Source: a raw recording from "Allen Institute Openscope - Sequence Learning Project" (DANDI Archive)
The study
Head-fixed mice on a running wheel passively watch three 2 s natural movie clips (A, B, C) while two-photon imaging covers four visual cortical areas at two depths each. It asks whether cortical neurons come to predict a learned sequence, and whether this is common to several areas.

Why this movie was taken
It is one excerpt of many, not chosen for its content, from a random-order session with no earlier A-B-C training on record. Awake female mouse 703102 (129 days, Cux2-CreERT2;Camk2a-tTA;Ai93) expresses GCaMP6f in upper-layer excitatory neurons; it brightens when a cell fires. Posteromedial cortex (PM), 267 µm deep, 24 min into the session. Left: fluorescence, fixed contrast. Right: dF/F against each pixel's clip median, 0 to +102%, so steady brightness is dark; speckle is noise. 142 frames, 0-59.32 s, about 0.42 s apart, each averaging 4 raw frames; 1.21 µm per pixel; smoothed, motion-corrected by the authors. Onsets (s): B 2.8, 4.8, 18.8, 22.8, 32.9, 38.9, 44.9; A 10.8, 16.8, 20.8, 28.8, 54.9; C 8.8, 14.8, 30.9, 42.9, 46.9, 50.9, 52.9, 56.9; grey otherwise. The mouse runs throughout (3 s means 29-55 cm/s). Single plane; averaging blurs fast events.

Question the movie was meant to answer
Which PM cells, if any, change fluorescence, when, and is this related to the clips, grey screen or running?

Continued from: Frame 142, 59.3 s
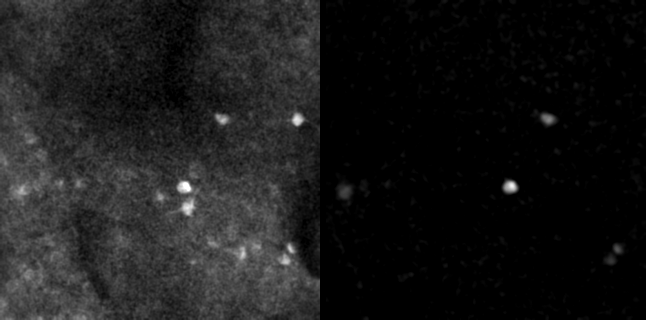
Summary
PM's Cux2-lineage excitatory neurons integrate visual, recurrent and state-related input. Their spikes admit calcium, GCaMP6f brightens, and the signal fades as calcium is cleared. Throughout this excerpt, a few cells burst strongly while most stay near baseline.

The largest repeated bursts come from one neuron. It fires at 0.8, 8.8, 28.6, 36.6, 42.9 and 50.5 s, always beginning late in grey or within about 0.2 s of its end. A hazy patch and tiny sub-somatic spots brighten before or with it in the same grey periods. All stay silent in the grey after A (12.8 s), where a different cell, beside the dark vessel, bursts at 13.9 s.

During clips, a modest cell beside the steady cluster responds 1.1-1.6 s into every B. A vessel-side cell fires in five of eight C clips, and a cell below the cluster in three. A dim-region neuron lights its soma and dendrites from 54.7 s, just before A. A weak diffuse rise follows B and C onset and is much briefer in A.

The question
Largely answered for this excerpt. The clearest clip response is to B: one cell rises 12-31% on average late in all seven B clips, whatever came before, and stays within 5% at the same delay in C, A and grey. Its vessel-side partner (20.6 and 24.4 s) is unreliable, and the early-B ring cell (39.5 and 45.4 s) also fires in C and on grey. The C candidates are weaker: the vessel-side cell fires 1.5-1.6 s into three C clips but 0.4-0.5 s into two others, and both it and the cell below the cluster also fire outside C. The clearest grey-linked activity is the group above, active in six of seven grey periods long enough to judge. The diffuse rise averages about 4.5% after B and 3% after C, but only 1.5%, for under half a second, after A. A recording of PM in the same mouse a week later has the same pattern, which favours a visual neuropil response over chance movement; leaked screen light is not excluded. Sideways movement is negligible. Running never stops and its speed does not visibly track the grey-linked bursts, so an effect of running itself is untested. One untrained excerpt cannot address prediction.

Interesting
1. The grey-linked neuron starts four bursts about 1.6 s after B or C ends (8.4, 36.6, 42.5 and 50.5 s), one later in a double grey (28.6 s), and none after A ends. The opening burst follows an unknown stimulus. This could be a delayed offset response that depends on the preceding clip. Confidence is moderate that it is grey-linked, but low for the clip dependence, which rests on one grey after A. Average all offsets across the session by preceding clip, and vary grey duration.

2. The spots usually rise 0.4-0.9 s after a clip ends, the patch next and the soma last. In the double grey at 24.8-28.8 s, spots and patch fade while the screen stays grey, so they look offset-triggered. They could be axons, dendrites or out-of-focus cells sharing one input. I am confident they brighten together on grey, but unsure what they are. Image faster in several planes, without frame averaging.

3. The dim-region neuron's dendrites flash three times (54.7, 55.5 and 56.4 s), then go dark by 57.2 s while its soma stays bright. Repeated bursts with fast clearance from thin processes fit, but a focus shift could mimic some of this. Confidence is moderate. Image volumetrically with a static structural marker.

